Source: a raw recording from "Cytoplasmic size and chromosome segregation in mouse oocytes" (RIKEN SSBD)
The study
The authors halve or double the cytoplasm of mouse oocytes, film them and controls through meiosis I, and ask whether cytoplasmic volume affects the spindle, chromosome alignment and anaphase entry.

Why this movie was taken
It is one of many recordings made to compare oocytes of different cytoplasmic size. Whether this one is halved, doubled or a control was not recorded, nor was the stage at the first frame. It was not selected for its content and may be uneventful. Left: confocal fluorescence, maximum projection of 11 planes 4 µm apart; green (EGFP) is probably spindle microtubules and magenta (mCherry) probably chromosomes, both inferred. Right: transmitted light, middle plane only. 0.119 µm per pixel, 53 µm field per panel; 200 frames about 4.87 min apart, 0 to 968.7 min. Frames are smoothed, gamma 0.8, fixed contrast per channel, bleaching uncorrected. 21 frames are missing and black. Whole-field jumps are probably microscope re-centring. Projection hides depth, and material outside the field or stack is not seen.

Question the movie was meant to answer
How do the green and magenta signals and the cell change over the recording, and do such changes depend on cytoplasmic volume?

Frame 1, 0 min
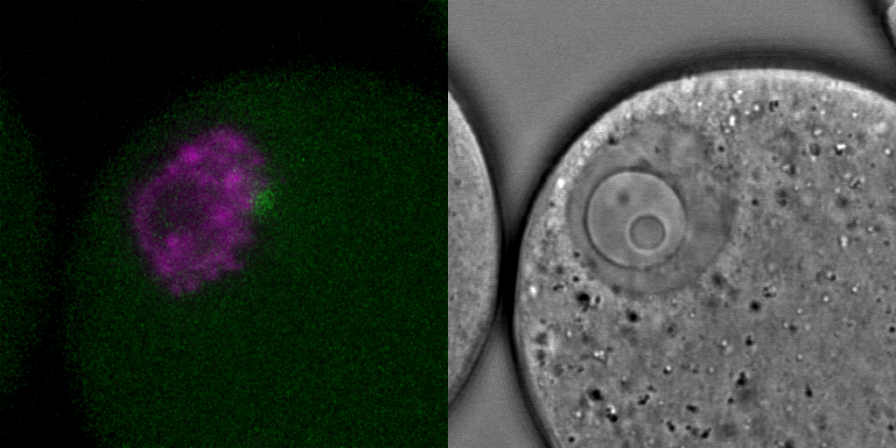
This mouse oocyte is still at the germinal vesicle stage, in or just leaving prophase I arrest. Its nucleus is intact, about 20 µm across and off-centre near the cortex, with a smooth outline and a large compact nucleolus that contains a vacuole-like cavity. The probable chromatin signal spreads through the nucleus with brighter patches, perhaps clustered pericentromeric heterochromatin, and is dim where the nucleolus sits. No separate condensed bivalents are resolved.

There is no spindle yet. The probable microtubule reporter is diffuse in the cytoplasm, as expected if most of it is unassembled or unbound, except for one focus about 3 µm wide at the nuclear edge. This is probably a microtubule-organizing centre (MTOC), since mouse oocytes lack centrioles and nucleate microtubules from such acentriolar centres and around chromosomes.

In other work, cAMP signalling holds CDK1 inactive during arrest. Once CDK1 activates, the nuclear envelope breaks down, MTOCs fragment, and microtubules form a ball that becomes bipolar. Bivalents then align, and APC/C drives anaphase and polar body extrusion once checkpoint signalling falls. Changing cytoplasmic volume could alter the supply of spindle components or dilute nuclear and kinetochore-derived factors. Part of this oocyte lies outside the field, but its visible arc fits a circle about 58 µm across. Mouse oocytes are usually 70-80 µm (PMC4728387), so it probably holds roughly half the normal volume, as a halved oocyte would, and no zona is seen around it. Its treatment was not recorded.

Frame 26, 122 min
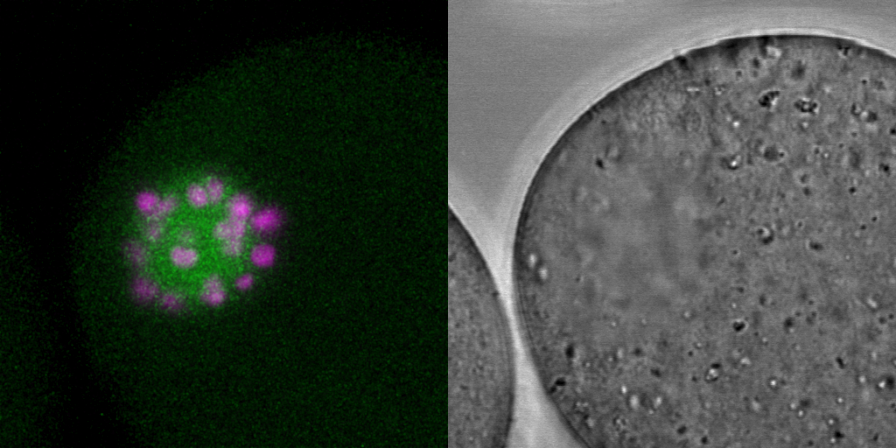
The oocyte has left prophase arrest and entered prometaphase I. At 10-15 min the nucleus still excludes the microtubule reporter while chromatin draws in around the nucleolus. The MTOC focus has already split into two strands about 10 µm apart along the nuclear edge, in line with the MTOC fragmentation known from other mouse oocytes. By 19 min the nuclear outline, nucleolus and exclusion are gone and the chromatin has gathered into a few dense clumps, so the envelope broke down between 15 and 19 min, probably as CDK1 activity rose.

Microtubules assemble next and unevenly. A patch appears on one side of the clump by 24 min, and by 34-39 min it has grown into an elongated mass about 16 µm long that runs past the chromosomes toward the cortex. MTOC fragments and chromatin-driven Ran-GTP probably both contribute. Frames from 44 to 63 min are missing. By 68 min the microtubules form a ball about 16 by 13 µm, and by 73-83 min the chromosomes are distinct bodies, many around its edge. In other mouse oocytes, growing microtubules push bivalents outward onto the ball's surface, which fits this spread.

From 83 to 122 min progress is slower: chromosomes shift, but the ball keeps its size, shows no clear poles and forms no plate. Granules remain sparse around it, suggesting the assembling spindle excludes larger organelles. Fewer than the expected 20 bivalents are resolved, probably because of overlap in projection.

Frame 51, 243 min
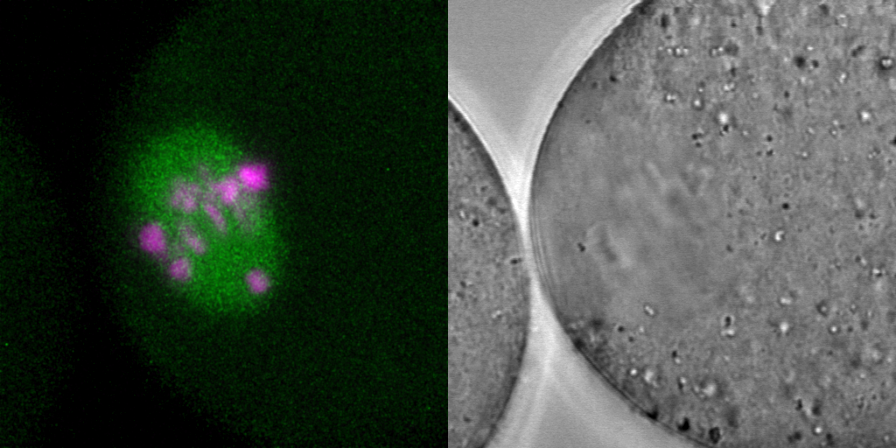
The spindle has become bipolar and the chromosomes are congressing, so the oocyte is in late prometaphase I. Until 204 min microtubules kept their rounded outline, about 16 µm long, with chromosomes shifting around and over it. Over the next 25 min the outline lengthens steadily to about 23-24 µm while its width stays near 14 µm, giving a broad, blunt-ended spindle with chromosomes banded across its middle. In other mouse oocytes, kinesin-5 (KIF11) slides antiparallel microtubules apart, turning a spherical array into a bipolar one (PMC12457643), and it probably did so here as MTOC material sorted to the poles. Lengthening at constant width would also fit a spindle already bipolar along the viewing axis that turns into view; the earlier ring of chromosomes would then be a belt seen end-on.

By 243 min several central bivalents are drawn out along the spindle axis, probably because kinetochores are being pulled toward opposite poles while cohesin still holds homologues together. At least one chromosome remains off the band, in one half-spindle, and there is no anaphase. One pole lies near the cortex, but this does not show migration, since the nucleus was already off-centre.

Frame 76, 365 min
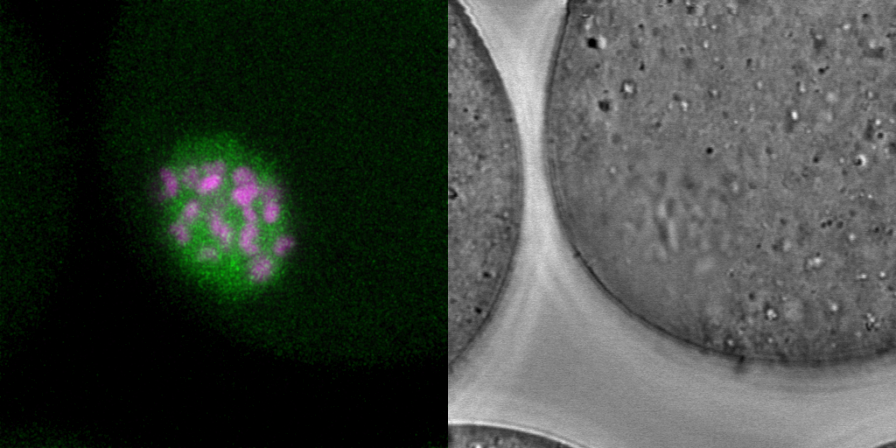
The oocyte is still in meiosis I before anaphase, and its spindle has probably turned so that we look more nearly along its axis. The bipolar outline shortens gradually while its width stays near 14-15 µm: about 20 µm long at 263 min, 18 µm at 280-307 min, and nearly round, 15-16 µm, at 336-346 min. Such slow foreshortening favours the turning explanation raised earlier, though a real loss of length or bipolarity cannot be excluded.

From 282 to 346 min chromosomes also occupy the interior, and roughly 20 bodies are resolved at 326 min, close to the full set of bivalents. In other mouse oocytes a belt of chromosomes on the spindle surface fills inward to form the plate as kinetochores attach, which would fit. Projection, however, cannot show whether these lie in one plane.

One chromosome sits at the margin at 326 and 346 min. By 365 min the spindle measures about 18 by 13 µm and microtubules extend beyond the chromosomes at two opposite ends, suggesting a tilt back toward side view. No chromosome sets separate and no polar body forms, consistent with APC/C still being restrained.

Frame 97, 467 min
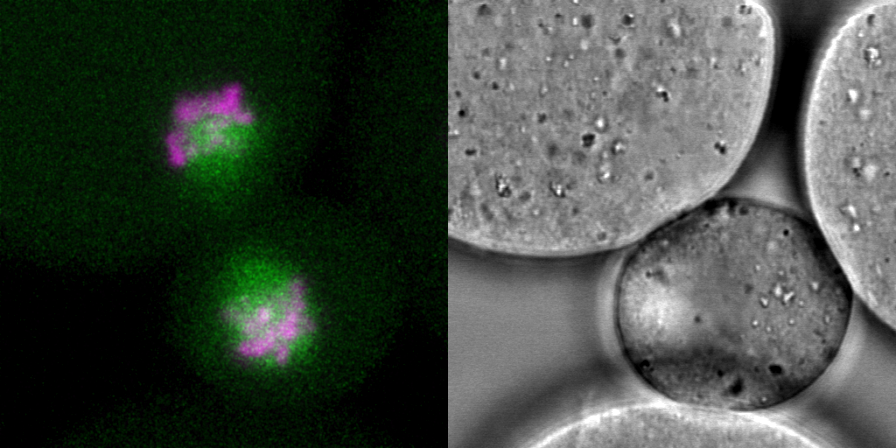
The oocyte enters and completes anaphase I and forms a polar body about 25-28 µm across, then remodels both microtubule arrays, probably on the way to meiosis II. At 380 min the chromosomes appear as smaller, more numerous bodies, probably homologues beginning to part. By 389 min anaphase is plain: two sets lie about 13 µm apart with microtubules between them. They are about 18 µm apart at 399 min, with one set inside a bulge, 24 µm at 404 min and 26 µm at 409 min, after which separation slows. APC/C has probably released separase to cleave arm cohesin, while midzone sliding pushes the sets apart.

A constriction pinches the midzone from about 404 min, leaves a thin bridge by 448-458 min and no visible bridge by 462 min, consistent with actomyosin ring closure, although abscission is not shown. Both sets loosen, and microtubules cluster beside them without a visible nucleus, as expected if CDK1 activity rises again.

A second, chromosome-free protrusion about 13-15 µm across appears at the oocyte cortex by 389 min, beside the forming polar body, and soon looks like a separate round body with faint reporter signal. It is probably a cortical bleb that took cytoplasm with it.

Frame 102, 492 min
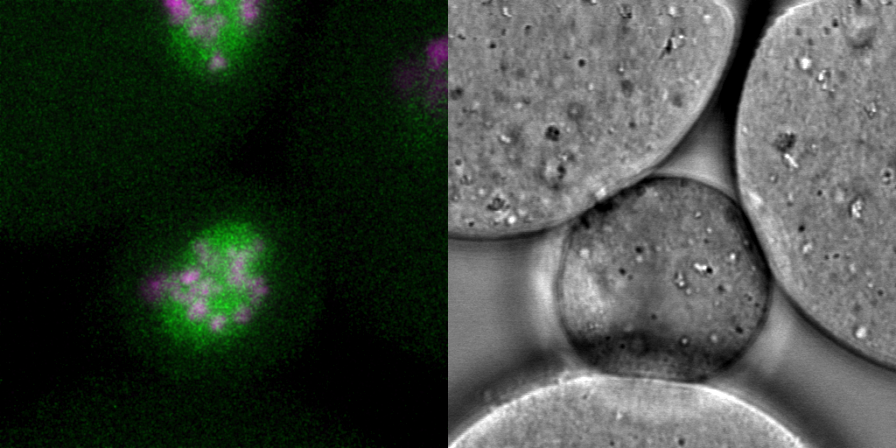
Both products of meiosis I have entered a prometaphase II-like state, going straight from division to spindle assembly. No nucleus forms and the chromosomes stay condensed, consistent with CDK1 rising again before S phase can begin.

In the oocyte, chromosomes form an arc on one face of the microtubules until 472 min, then spread around a denser, rounder mass by 477-482 min. The polar body follows somewhat later: its loose cluster separates into distinct bodies, probably dyads, by 487-492 min. Chromatin-driven nucleation and inherited MTOC material could build both arrays, which are similar in size at about 10-14 µm despite unequal cell volumes. Neither shows clear poles or a plate.

The two arrays move from about 25 to 30 µm apart by 487 min. With the midzone gone, this is more likely the spindle shifting within the oocyte or the polar body rolling than anaphase.

Condensed chromatin comes back to the edge of view in a large neighbouring cell, probably another oocyte. It lies across the polar body from the chromosome-free body, which is therefore still best explained as a bleb or cytoplasmic fragment.

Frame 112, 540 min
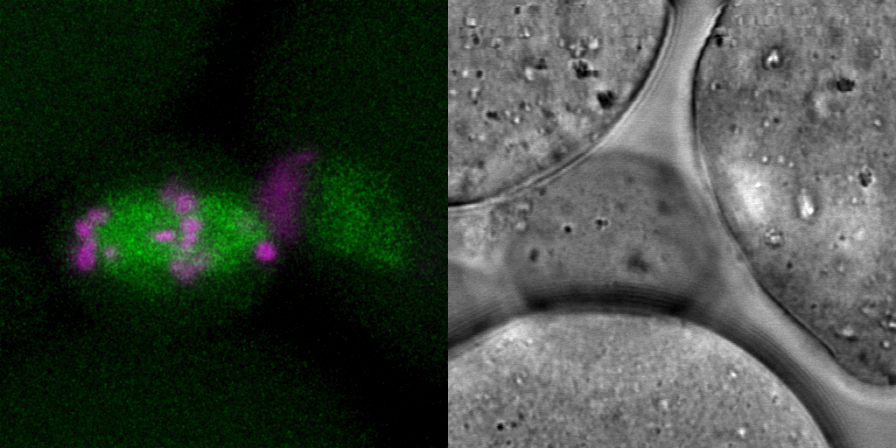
The polar body's spindle turns bipolar and its chromosomes congress, but incompletely. The rounded microtubule mass of 492 min is elongated by 501 min, and its outermost chromosomes lie about 19 µm apart. By 526-531 min this span reaches about 23 µm, most of the cell's width. Over the same period many chromosomes gather into a central band, probably as kinetochores biorient. Others remain at both poles through 540 min, probably lacking opposite attachments. The persistent central band argues against anaphase.

The oocyte's own array remains round at 516 min, with many chromosomes near its rim. It is either still prometaphase-like or seen end-on, and is out of view by 540 min.

The neighbour is a separate large cell, probably another oocyte, and enters anaphase. Its plate persists to 521 min, and by 531 min two sets lie about 13 µm apart, consistent with APC/C activating separase. At 540 min one set abuts the cortex facing the polar body. The small chromosome-free body is still there at 497-506 min, on the polar body's opposite side, as expected for a fragment shed during the first division.

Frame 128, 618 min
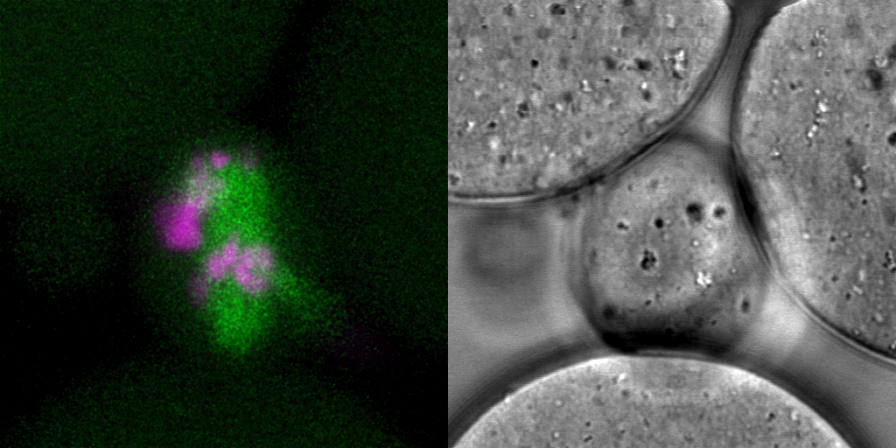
The neighbouring oocyte carries its anaphase further and begins to cleave, while the polar body's spindle stays in a prometaphase-like state. At 545-550 min the neighbour's margin is drawn into a sharp notch where its microtubule bundle crosses it, probably the start of its own polar body extrusion. At 555-565 min the bundle runs from a dense chromosome mass to faint chromatin about 25 µm away, crossing the polar body's spindle in projection. It is probably the neighbour's midzone, with one chromosome set entering a bulge above or below the polar body. A tripolar spindle is less likely, because the third arm carries no chromosomes of its own. By 618 min only a faint, tapered strand remains, as expected if the midzone is constricting and disassembling; completion of cytokinesis is not visible.

The polar body's spindle changes orientation repeatedly, perhaps as the cell rolls: its projected length falls from about 22 µm to 18 µm at 584-589 min and recovers to about 23 µm by 608 min, so it probably tilts rather than shrinks. Chromosomes cap both poles at 565 min, whereas by 604-618 min one pole looks clear and a central band persists. Some stragglers have probably congressed, although overlap with the neighbour's set prevents counting. The remaining polar chromosomes suggest incomplete biorientation, and no anaphase follows here.

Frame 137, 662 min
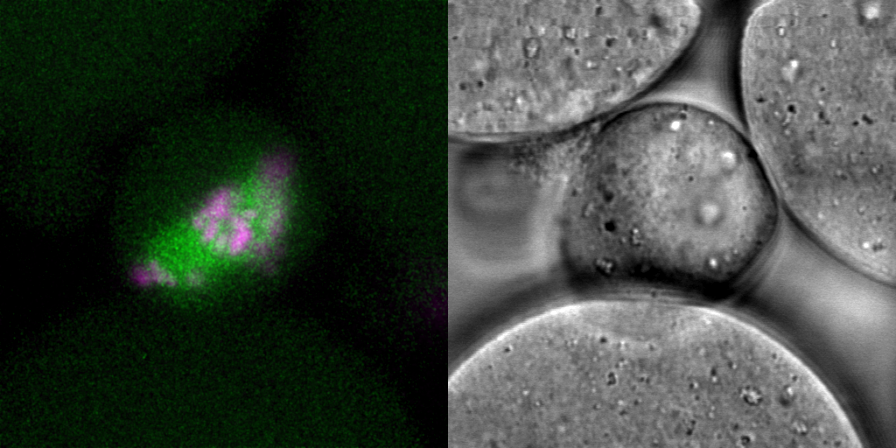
The polar body's spindle stays bipolar and about 20-22 µm long without entering anaphase, while the neighbour's microtubules and chromosome set part from it. From 618 to 633 min the tapered strand detaches from the polar body's spindle, then recedes toward the distal chromatin and is gone by 662 min. This fits a separate cell's broken or constricted midzone and further weakens the tripolar-spindle idea, though drift between the cells could carry it away. The neighbour's chromosome set spreads into an arc at 643-647 min, shortens by 652 min and leaves at most a faint patch at 662 min, probably by turning or leaving the stack rather than losing chromatin.

The polar body's spindle swings oblique, consistent with rolling. Two small chromosome bodies reappear at the formerly clear pole by 643 min, so the stragglers I thought had congressed may only have been hidden, or were never stably attached. The centre remains crowded but is not a tight plate, consistent with persistent incomplete biorientation.

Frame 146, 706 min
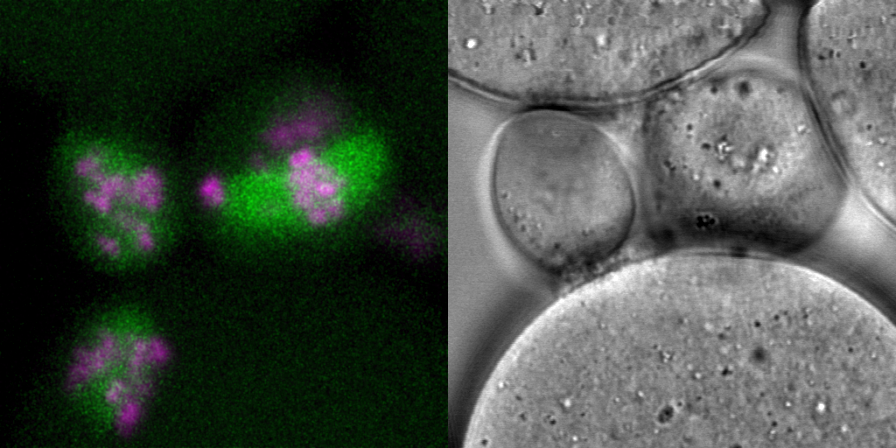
The polar body's spindle remains bipolar and about 22 µm long, with no anaphase, so it is probably held by checkpoint signalling or a metaphase II-type APC/C block. Most chromosomes stay clustered near midspindle. One pole clears by 672 min, but chromatin persists at the other and by 691 min sits as a compact body at or just beyond the tip, suggesting stable failure to biorient. Faint chromatin without an obvious spindle reappears beside it from 677 min, supporting the idea that the neighbour's set had left the stack rather than been lost.

Two more sets of chromosomes with microtubule-reporter signal come into view. One is scattered through a smaller cell about 16-20 µm across, whose reporter signal fills most of the cell. The other, about 12-14 µm long, lies just inside the margin of the large oocyte that this small cell touches. That oocyte sits across the polar body from the original one, so this is not the original oocyte's array returning. Neither has clear poles; both are prometaphase-like or seen end-on. The pair are probably the oocyte and polar body of another first division, though kinship is not shown. Because the small cell's signal nearly fills it, the pair says little about how spindle size scales with cytoplasm.

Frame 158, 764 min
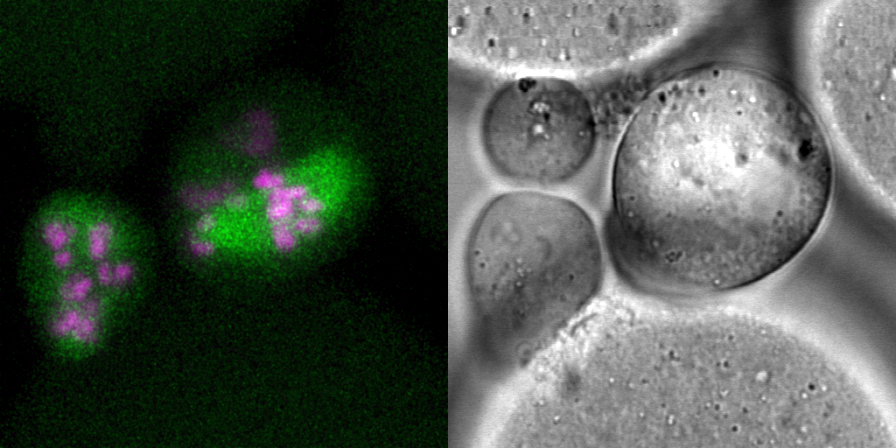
The polar body's spindle stays bipolar, about 21-24 µm long and without anaphase, so its block persists. Its central chromosomes remain clustered but are not a tight plate. The compact chromatin at one tip resolves into two or three bodies by 745 min, and some remains there at 764 min, so several chromosomes probably still lack stable biorientation. Dimmer chromatin beside the spindle lies within this cell's projected outline, so it may include this cell's own stragglers rather than only the neighbour's set.

The smaller adjacent cell keeps its chromosomes condensed and scattered, with no poles or plate. Its probable microtubule signal fills most of the cell, so much of it may be unassembled reporter.

A third cell, about 13 µm across, carries weak, even microtubule-reporter signal but no visible chromatin. It matches in size and place the chromosome-free body that appeared at the first division, so it is probably a lasting anucleate fragment of that oocyte. The array in the large oocyte fades by 716 min, probably leaving the stack.

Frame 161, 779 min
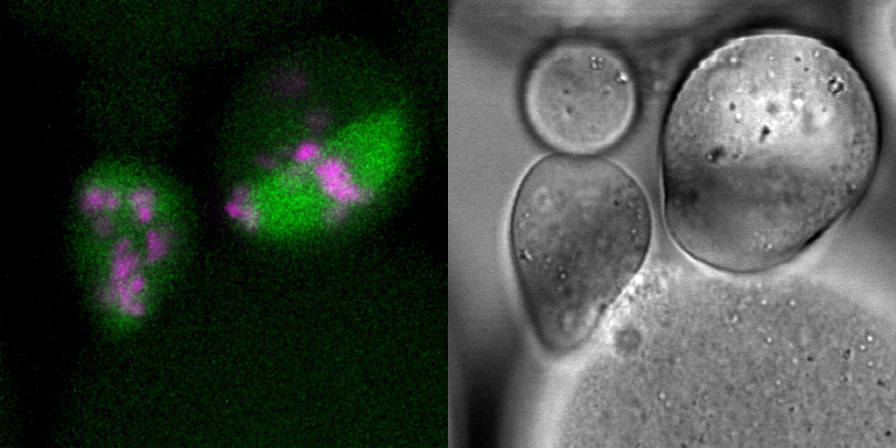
The polar body's spindle is still bipolar, about 22-23 µm long and without anaphase, but its central chromosomes look somewhat more plate-like. The band across midspindle narrows a little at each step, from about 5 µm deep along the spindle axis at 764 min to 4 µm at 774 min and 3.5 µm at 779 min. Balanced kinetochore pulling may be tightening alignment. However, the band was already about as narrow for a time near 745 min, so the spindle may instead be rocking closer to edge-on, and the cells also change focus at the last step.

At least two chromosome bodies stay at one pole throughout, so biorientation remains incomplete whichever explanation holds. They could sustain checkpoint signalling, although a metaphase II-type block would also fit. The dim chromatin beside the spindle fades by 779 min, more likely leaving the stack than degrading. The cell's margin flattens beside the spindle, but no furrow deepens.

The smaller adjacent cell's chromosomes stay condensed and scattered, without evident poles or a plate.

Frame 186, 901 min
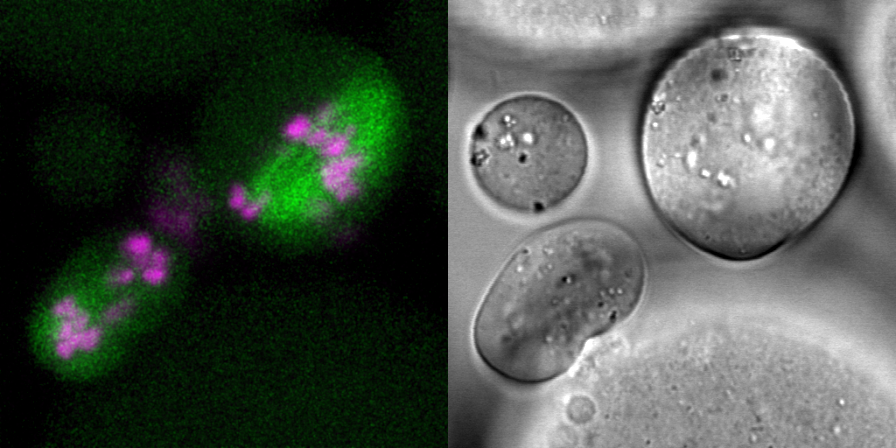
The polar body's spindle remains bipolar and without anaphase, so its block persists. Its plate-like band is narrowest and most nearly edge-on at 808-818 min, about 3 µm deep. From about 832 min it broadens to 4-5 µm and separate bodies, and by 901 min it is a loose, bent array, either because alignment is weakening or because the rolling spindle tilts its plate. A chromosome pair stays at the same pole throughout, probably never stably bioriented.

In the smaller adjacent cell, scattered chromosomes gather toward opposite ends from about 800 min, reaching two groups about 10-12 µm apart by 842 min that then move no farther apart. The cell lengthens to about 22 by 10 µm by 830-870 min, then shortens to about 19 µm by 901 min as one side notches where it touches the large oocyte. A late, disordered anaphase is possible, but no clear midzone forms, separation stalls, the chromosomes already favoured both ends, and contact could cause the notch.

At 876-891 min dim chromatin appears as an arc of separate bodies around weak microtubule-reporter signal, partly outside the outlines of both cells. It is probably another cell's spindle above or below them, perhaps in the neighbour's polar body, rather than this polar body's stragglers.

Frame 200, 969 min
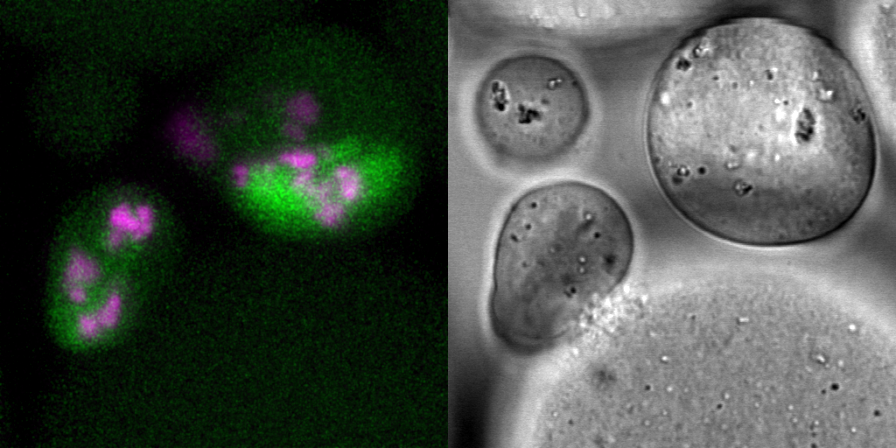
The polar body's spindle stays bipolar, about 21 µm long and without anaphase to the end, so its block persists. It swings from oblique until it lies along the cell margin. Its central chromosomes remain loosely grouped, and chromatin persists at the same pole, again suggesting incomplete biorientation.

The cortex nearest the spindle repeatedly bulges and flattens, then is smoothly rounded at 969 min, with no furrow. In other mouse oocytes, chromatin-derived Ran-GTP remodels cortical actomyosin, which could explain this; contact or rolling could too. Larger granules largely stay out of the spindle region.

In the smaller cell, the lower chromosome group splits by 935 min, leaving three clusters. Its notch shifts and shallows without cleaving the cell. This weakens the late-anaphase idea and favours scattered, condensed chromosomes without an organised spindle.

Dim chromatin reappears by 959 min inside and beside the polar body's outline, so its owner stays unresolved. This oocyte's arc suggests about half the usual volume, but with its treatment unrecorded and no matched comparison, this movie alone cannot test volume dependence.

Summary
Mouse oocytes assemble spindles without centrioles, using MTOCs and chromatin-driven nucleation, and chromosomes segregate once APC/C activates separase. This oocyte starts with an intact nucleus and one MTOC focus, which splits at the nuclear edge by 10-15 min. The nucleus breaks down by 19 min. Microtubules appear beside the chromatin by 24 min and form a ball by 68 min, with chromosomes around it by 73-83 min. The outline lengthens to about 23-24 µm from 204 to 229 min, then foreshortens slowly until nearly round at 336-346 min, probably because the spindle turns. Roughly 20 bodies are resolved at 326 min.

Anaphase I begins at 380-389 min. A polar body 25-28 µm across forms beside a smaller chromosome-free bleb that persists as a fragment, and the microtubule bridge disappears by 462 min. Both products keep condensed chromosomes, form no nucleus, and rebuild microtubule arrays by 492 min. The oocyte's array then leaves view. The polar body's spindle is bipolar by about 501-531 min, but some chromosomes persist at a pole and no anaphase occurs by 969 min. A neighbouring oocyte enters anaphase around 531 min, and its margin notches at 545-550 min.

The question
Partly: the movie describes the signals and cell changes, but does not settle volume dependence. Chromatin changes from a nuclear mass to discrete chromosomes, then two sets (0-122 and 380-409 min). The microtubule reporter changes from diffuse with one focus to a ball, spindle, midzone, and new arrays (24-492 min). The oocyte divides unequally by 462 min, about 6.1 h from nuclear breakdown to anaphase onset.

The treatment is unrecorded, but the oocyte's arc fits a circle about 58 µm across, against the usual 70-80 µm (PMC4728387) and 72-76 µm in two zona-enclosed oocytes of the same series. That is roughly half the volume, so it is probably a halved oocyte. Timing does not sort simply by size: a 72 µm oocyte took nearly 7 h, and another 58 µm oocyte over 9 h. Projection and spindle rotation also hide alignment before anaphase.

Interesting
1. Spindle length and cell size are linked only loosely. The longest projected meiosis I spindle is about 24 µm here, 30 µm in the other 58 µm oocyte, and 34-38 µm in the two larger ones, yet the much smaller polar body builds one of 20-24 µm. Meiosis I length may scale with volume while stage or a minimum size sets the polar body's. Confidence in the projected lengths is moderate, in scaling low with four oocytes. Measuring 3D lengths in stage-matched halved, control and doubled oocytes would test this.

2. The polar body holds a bipolar spindle for over 7 h with chromatin at one pole (531-969 min). The polar body of another oocyte in the series also keeps a central band with chromosomes at its poles, so this may be common. Either unattached kinetochores sustain the checkpoint or a metaphase II-type APC/C block operates. Confidence is high that no anaphase was seen, low about cause. MAD2 imaging, then MPS1 inhibition or EMI2 depletion, would separate these.

3. A smaller cell, probably another oocyte's polar body, keeps condensed, scattered chromosomes without clear poles (686-969 min). It may have too little MTOC material or space, or be degenerating. Confidence is moderate for the disorder, low for its cause and origin. Lineage tracking, pericentrin and viability markers, and controlled cytoplasm removal would help.

